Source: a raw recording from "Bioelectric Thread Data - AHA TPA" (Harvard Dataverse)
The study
Fibrin threads seeded with human iPSC-derived cardiomyocytes (WTC-GCaMP6f line) are meant to carry excitation between pieces of heart tissue. Here such threads were sutured into a healthy, isolated, Langendorff-perfused rat heart.

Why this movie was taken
It is one of repeated trials on one heart that received three sutures in turn, collected to test delivery by suturing. This trial shows the left ventricle with suture 3, paced at 1 Hz: 16 pulses, first at 0.58 s, then every 1.000 s. The electrode site is not recorded (probably the suture), and a pulse does not imply a response. Left: raw fluorescence, grey. Right: dF/F, 0-28.8%, square-root scale, black-purple-orange-pale yellow, against a running 4 s baseline, lightly smoothed, damped in dim areas. The channel mixes GCaMP6f calcium (human cells only) with a weak di-4-ANEPPS voltage signal from the rat heart (1-2%, brightening on depolarisation). 546 frames of 30 ms, averaged from 1 ms frames, cover 0-16.38 s; only about 273 are distinct in this file. The field is about 10 mm per panel (last logged value). No structure is labelled. Motion is not corrected, so edge flicker can be movement and glow beside tissue scattered light; use of a contraction blocker is not recorded.

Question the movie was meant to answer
Does fluorescence change during 1 Hz pacing, where, and with what timing relative to the pulses?

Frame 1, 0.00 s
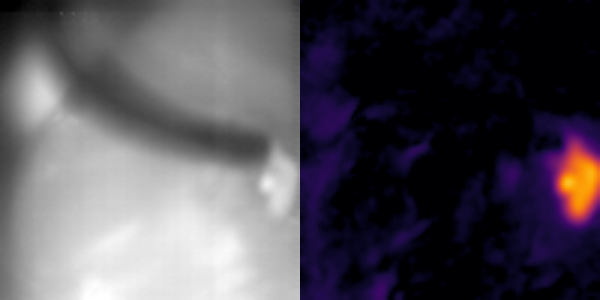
This is a perfused rat left ventricle carrying a sutured fibrin thread seeded with human cardiomyocytes. In these cells, depolarisation opens L-type calcium channels, and the entering calcium triggers further release from the sarcoplasmic reticulum. GCaMP6f binds that calcium and brightens, then dims over hundreds of milliseconds as SERCA and the sodium-calcium exchanger clear it. The rat myocytes lack GCaMP and report only a 1-2% voltage signal. Pacing at 1 Hz will test whether the grafted cells survived suturing, whether they follow each pulse, and whether activity appears in the host beside them.

The human cells already seem to be in high calcium before the first pulse, which is due at 0.58 s. A compact patch at the edge of the field, beside the end of the dark band, stands roughly 15-20% above baseline, too much for the rat voltage dye, so it is probably exposed, cell-laden suture. It could be beating spontaneously or be partway through a transient begun before recording; one frame cannot say which. The bright mass at the band's other end shows little dF/F, so raw brightness alone does not mark active cells. The surrounding ventricle is nearly quiet, and the faint halo around the patch may be scattered light. The dark band's identity is unknown.

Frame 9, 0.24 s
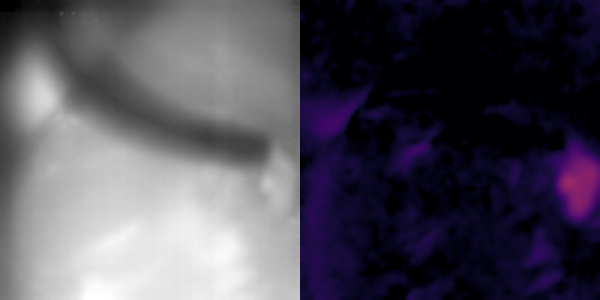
The human cells are clearing calcium from a beat that began before recording. The whole patch dims together and steadily, from roughly 17-18% to about 4% above baseline, in 0.24 s. This is the pace expected as SERCA and the sodium-calcium exchanger empty the cytosol, with GCaMP6f's own unbinding adding some lag. The earlier question is partly settled: the cells were on the falling limb of a transient. The first listed pulse is still to come, so this beat could be spontaneous, driven by the host, or the answer to a stimulus given before recording; nothing here yet separates them.

The rat ventricle may have fired its own beat at 0.21 s. A faint rise of about 1% spread across the muscle on both sides of the dark band, then largely vanished by 0.24 s. That suits the short rat action potential reported by di-4-ANEPPS, but one brief flash could also be an illumination fluctuation, so it needs to recur. The patch kept falling through it, showing no response so far. Smaller streaks along tissue edges are probably movement.

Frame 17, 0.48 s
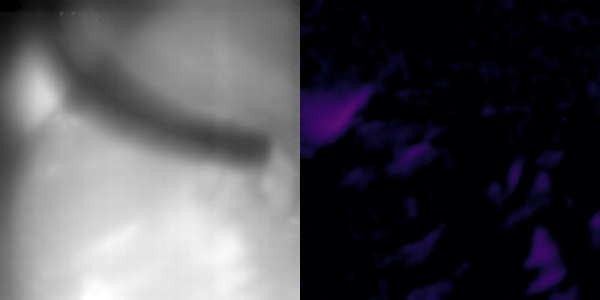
The human cells have finished clearing calcium and appear to be at rest just before the first pulse. Signal across the patch falls from about 4% to about 0.5% by 0.39 s and reaches the display floor by 0.45 s, with no second rise. The fall is smooth, with the end nearest the band slightly ahead of the rest, as expected when SERCA and the sodium-calcium exchanger work against a shrinking calcium load. With about 0.1 s left, the cells start pacing near diastole, so a new transient should stand out clearly.

The rat ventricle is probably moving. While the patch fades, small streaks along the bright tissue features strengthen, as does a wedge along the edge of the bright mass at the band's far end. Their edge-bound shapes and opposite time course fit displacement better than calcium release. If the flash at 0.21 s was a host beat, contraction or relaxation could follow it like this, which modestly supports that reading, but the flash itself has not recurred.

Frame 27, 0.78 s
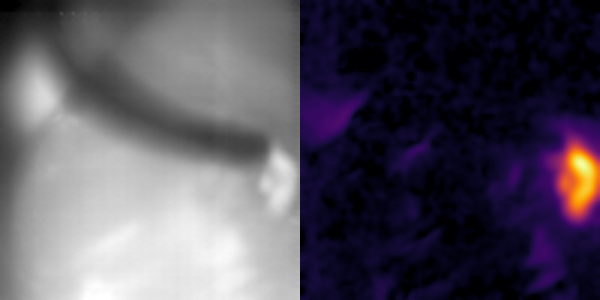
The human cells fire a new calcium transient just after the first pulse at 0.58 s. The rise starts by 0.63 s as a small spot beside the end of the dark band and enters the outer side of the patch by 0.69 s. By 0.78 s the near-band end reaches about 24% and the outer side 20%, while the inner side has only begun to fill, at about 12%. This staggered order suggests excitation passing from cell to cell, probably through gap junctions, although local differences in calcium release or motion could contribute. The delay of about 0.05 s fits capture by the pulse, but a single response could also be a spontaneous beat or host-driven. The dark band is probably the pacing lead: an unpaced recording logged for the same suture lacks it, and the cells at its tip fire first.

The rat ventricle flashes again at 0.54 s, about 0.33 s after the first flash, and is already fading at 0.57 s, so this beat precedes the pulse. Its recurrence and uneven fading favour an intrinsic host beat over an illumination fluctuation. No comparable host flash follows the human transient so far, and the glow hugging the patch may be scattered light.

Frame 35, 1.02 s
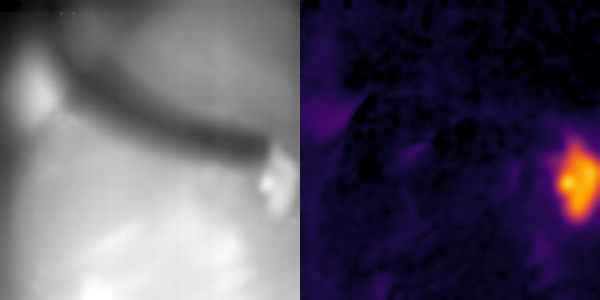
The human cells peak and then begin clearing calcium, while the rat ventricle beats at its own rate. The crest passes along the patch in the same order as the onset: nearest the band at 0.84 s, outer side near 0.90 s, inner spot at 0.93 s, about 0.26 to 0.35 s after the pulse. Signal then falls to roughly 15-20% by 1.02 s as removal overtakes release. The inner spot filled late and now stays brighter than its surroundings, which fits its later activation, though motion could contribute.

The ventricle flashes a third time at 0.87 s, 0.33 s after the last, implying about 3 beats per second. The muscle far from the patch dims first and edge streaks sharpen by 0.90-0.93 s, probably contraction; the glow hugging the patch may be scattered light.

Three host beats span nearly one pacing interval, so timing alone cannot yet exclude host drive of the human cells. The patch is also near its 0.00 s level and falling, about one second later. The beat under way at the start therefore lies roughly one pacing interval before this one: prior pacing, host drive or a roughly 1 Hz intrinsic rhythm all fit.

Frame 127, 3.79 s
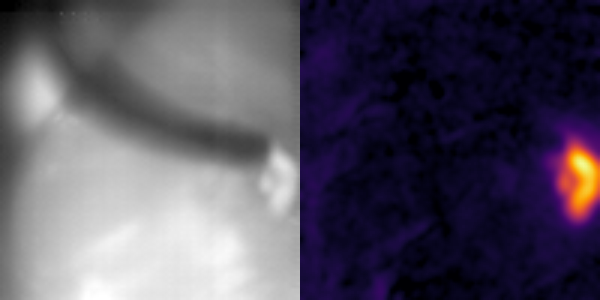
The human cells keep a steady one-beat-per-second rhythm in step with the pulses, without obvious fatigue. They peak near 2.89 s, about 0.3 s after the 2.58 s pulse, then clear their calcium by 3.55 s. A new spot appears beside the end of the dark band by 3.67 s, after the 3.58 s pulse. The outer side fills by 3.79 s while the inner side lags, much as at 0.78 s and 2.77 s, each about 0.2 s after a pulse. That repeated order strengthens the case for a fixed activation route rather than random beating, and return to rest each time suggests SERCA and the sodium-calcium exchanger keep up at 1 Hz. Capture is likely, but the beat before the first listed pulse fits the same rhythm, so earlier pacing or an intrinsic near-1 Hz beat remains possible.

The rat muscle keeps its 0.33 s beat, and the tissue shifts back and forth after each flash, so the ventricle is contracting. One beat in three falls almost on the pulse: 0.54 s preceded it by about 0.04 s, while 1.56, 2.56 and 3.58 s come within about 0.02 s. Those beats arrive on schedule, so the pulses are not resetting the host. The whole ventricle also shifts by about 30 to 40 µm between 1.9 and 2.4 s without disturbing either rhythm.

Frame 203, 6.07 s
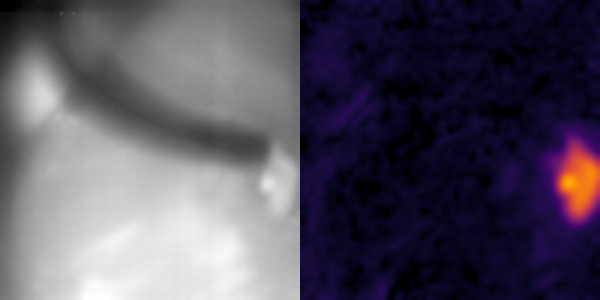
The human cells keep beating once per pulse, with no sign of fatigue or lost conduction. They are at rest at 5.56 s, just before the 5.58 s pulse. Calcium rises beside the end of the dark band by 5.68 s, has filled the outer side by 5.83 s and reaches the inner spot fully by 5.95 s. By 6.07 s removal dominates, leaving the patch slightly below its level at 5.05 s, one cycle earlier and at a slightly earlier phase. The same entry point and order suggest a stable route through coupled cells, although motion may still shape the inner spot.

The rat muscle brightens broadly at 5.59 s, while the patch is dark, and again at 5.95 s, so these are host beats rather than scattered light. They are drifting against the pulses. The host beat nearest each pulse came about 0.04 s before it at the start and now comes just after it, while the human cells still reach half-height 0.11 s after every pulse, within a few milliseconds. A graft driven by every third host beat would have shifted by the same 0.04 s. It has not, which argues against host drive and for pulse capture. An intrinsic rhythm would have to match 1 Hz very closely.

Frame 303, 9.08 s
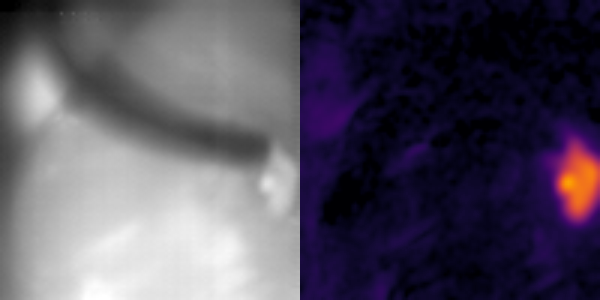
The human cells still complete one full calcium cycle per pulse at about 9 s, so excitability and calcium handling have not visibly run down. They are at rest at 8.57 s, then calcium appears beside the end of the dark band by 8.69 s, after the 8.58 s pulse. The outer side nears its maximum by 8.84 s while the inner spot fills by 8.96 s. At 9.08 s they are clearing calcium from almost the same level as at 6.07 s, both about half a second after a pulse.

The rat ventricle brightens at 8.30, 8.63 and 8.96 s, consistent with its roughly 0.33 s interval. The 8.30 s flash comes while the patch is dim, so scattered light cannot explain it; the 8.96 s flash is just as clear in muscle away from the suture.

The host keeps sliding later against the pulses: its nearest beat, about 0.04 s before the first pulse, now falls about 0.02 s after it, a drift near 0.06 s. The human upstroke has stayed within about 5 ms of its place after each pulse. The near 3:1 ratio is therefore not a lock, and host drive of the graft is now unlikely.

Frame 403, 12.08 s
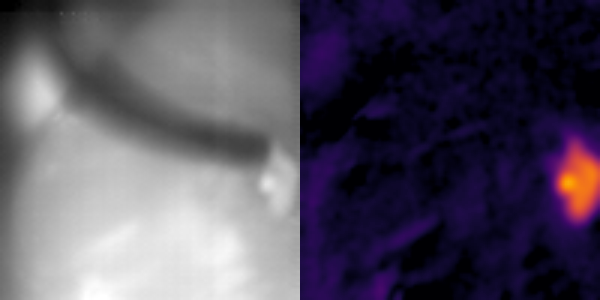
The human cells are still beating once per pulse at 12 s, with no visible loss of calcium release, clearance or conduction. They relax by 11.57 s. Calcium then reappears beside the end of the dark band by 11.69 s, after the 11.58 s pulse, and the outer side is near its maximum by 11.84 s. The inner spot catches up only by 11.96 s. It reaches half-height about 0.06 s after the outer side and 0.10 s after the near-band end, 0.7 to 0.9 mm away. That is under 1 cm/s, against roughly 10-30 cm/s in human iPSC-derived cardiomyocyte tissues [PMC13349655]. Once it starts, the inner spot rises about as steeply as the rest, and the lag hardly varies from beat to beat. Late arrival through weakly coupled or winding strands therefore fits better than slow release or motion.

The rat ventricle flashes at 11.30, 11.63 and 11.96 s on both sides of the dark band. The whole ventricle shifted again by some tens of micrometres around 10.0-10.4 s, with neither rhythm interrupted. Host beats still edge later against the pulses, now about 0.03 s after them at the nearest, while the human upstroke keeps its fixed delay. Pulse capture remains the best reading; 3:1 host drive does not fit.

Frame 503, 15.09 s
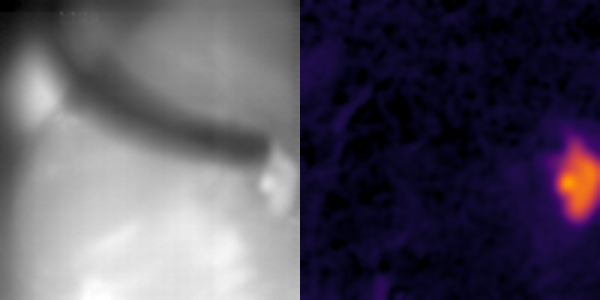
The human cells are still completing one calcium cycle per pulse after 15 of the 16 pulses, so excitability, calcium clearance and the activation route have held throughout. They rest at 14.58 s, when the pulse is due. Calcium rises beside the end of the dark band by 14.70 s while the inner spot is still dark. The outer side is near its maximum by 14.85 s and the inner spot fills by 14.97 s. At 15.09 s clearance has returned the patch to about its 12.08 s level, without visible calcium build-up between beats.

The rat ventricle flashes at 14.31, about 14.65 and 14.97 s. The middle beat comes about 0.03 s after the pulse, just before the human upstroke, but it is on the host's own schedule and not an added or advanced beat. Over the run the host beat nearest each pulse has passed from about 0.04 s before it to 0.03 s after, while the human upstroke has kept its delay to within a few milliseconds. The cells therefore follow the pulses, not the host, and each tissue beats regularly without visibly disturbing the other. Transmission between them is not shown.

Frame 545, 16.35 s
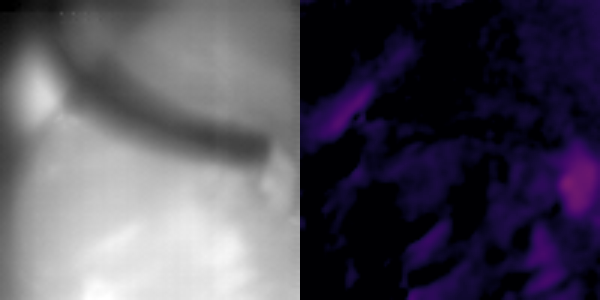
The human cells answer the sixteenth pulse as they answered the earlier ones, so the graft ends the run still excitable. They are at rest by 15.51 s. After the 15.58 s pulse, calcium has entered the outer side by 15.72 s while the inner spot is still nearly dark. The whole patch is near its peak by 15.93 s, then clears to about 2-3% by 16.35 s, a little below its 15.30 s level because the phase is slightly later. Peak height is only about 6% below the first beat, which bleaching could explain.

The rat ventricle flashes at 15.30 s and keeps its rhythm to the end, with further flashes near 15.65, 15.99 and 16.32 s. Edge streaks and a wedge by the bright mass strengthen at 15.93 s, shift at 16.14 s and return by 16.35 s as the muscle contracts and relaxes with these beats. The movement had been small near 15 s and swells again, much as it has waxed and waned about every 2 s; the host rhythm itself does not change.

Across sixteen pulses the human upstroke kept its delay to within a few milliseconds while the host slid about 0.07 s later. That favours pulse capture and excludes a fixed 3:1 host drive. Transmission into the host is not shown.

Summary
Depolarised human cardiomyocytes take in calcium, release more from their stores, then clear it through SERCA and sodium-calcium exchange; GCaMP6f reports each cycle. A graft patch beside the end of the dark band (probably exposed suture, the band probably the pacing lead) was already finishing a beat at 0.00 s and was at rest by 0.45 s. After the first pulse at 0.58 s, calcium appeared nearest the band by 0.63 s, spread along the outer side, reached the inner spot last, and peaked between 0.84 and 0.93 s at over 20% above baseline. Sixteen such transients followed, one per pulse, each returning to rest, with the near-band end leading and only about 6% loss of height. Thus excitability and calcium clearance held throughout.

The rat ventricle gave weak, broad flashes of about 1% at 0.21, 0.54 and 0.87 s and kept them to the end, every 0.335 s, or about 3 per second. The tissue moved after each flash, so the host was contracting.

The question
Yes, in the human cell patch. Fluorescence starts up about 0.05 s after each of the sixteen pulses, reaches half-height at 0.11 s beside the band and 0.20 s at the inner spot, and peaks 0.25 to 0.35 s after the pulse. The half-height delay beside the band varies by only 1 to 2 ms. The ventricle also flashes, but on its own clock: its nearest beat slid from about 0.04 s before the pulse to 0.04 s after it, and no beat was added or reset. The graft did not follow that slide, so fixed 3:1 host drive is excluded and pulse capture is the strong reading. Sister trials agree: at 1.5 Hz the patch followed nearly every pulse, and at 2 Hz it dropped many, while an unpaced view logged for suture 3 showed no graft-sized transients. Transmission from graft to host, or host to graft, is not shown.

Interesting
The inner spot reaches half-height about 0.06 s after the outer side and 0.10 s after the near-band end, under 1 cm/s over less than 1 mm. Human iPSC-derived cardiomyocyte tissues conduct at roughly 10-30 cm/s [PMC13349655] and stem-cell grafts in guinea pig hearts below 10 cm/s [PMC7523067]. Its rise is as steep as elsewhere and the lag repeats on every beat, so weak coupling or a winding path is more likely than slow release or motion. The delay is certain, its cause is not. Faster voltage imaging, then connexin-43 staining, would test this.

The host beats almost three times per pulse yet drifts by about 0.07 s in 15 s, so the ratio looks coincidental. Human heart patches that stayed uncoupled on rat hearts beat on their own at about 68 per minute [PMC4498815]; an intrinsic rhythm here would have to match 1.000 Hz, which is unlikely. A simultaneous ECG would confirm the independence.

The beat under way at 0.00 s lies about 1.03 s before the first paced one. A repeat at 1 Hz and a 1.5 Hz trial also open with a beat about one pulse interval early, so pacing was probably already running; the trigger record before the movie would decide.

Host movement waxes and wanes about every 2 s, with components near 3.0 and 3.5 per second. The second could be atria beating at another rate or the perfusion pump; this is a guess.

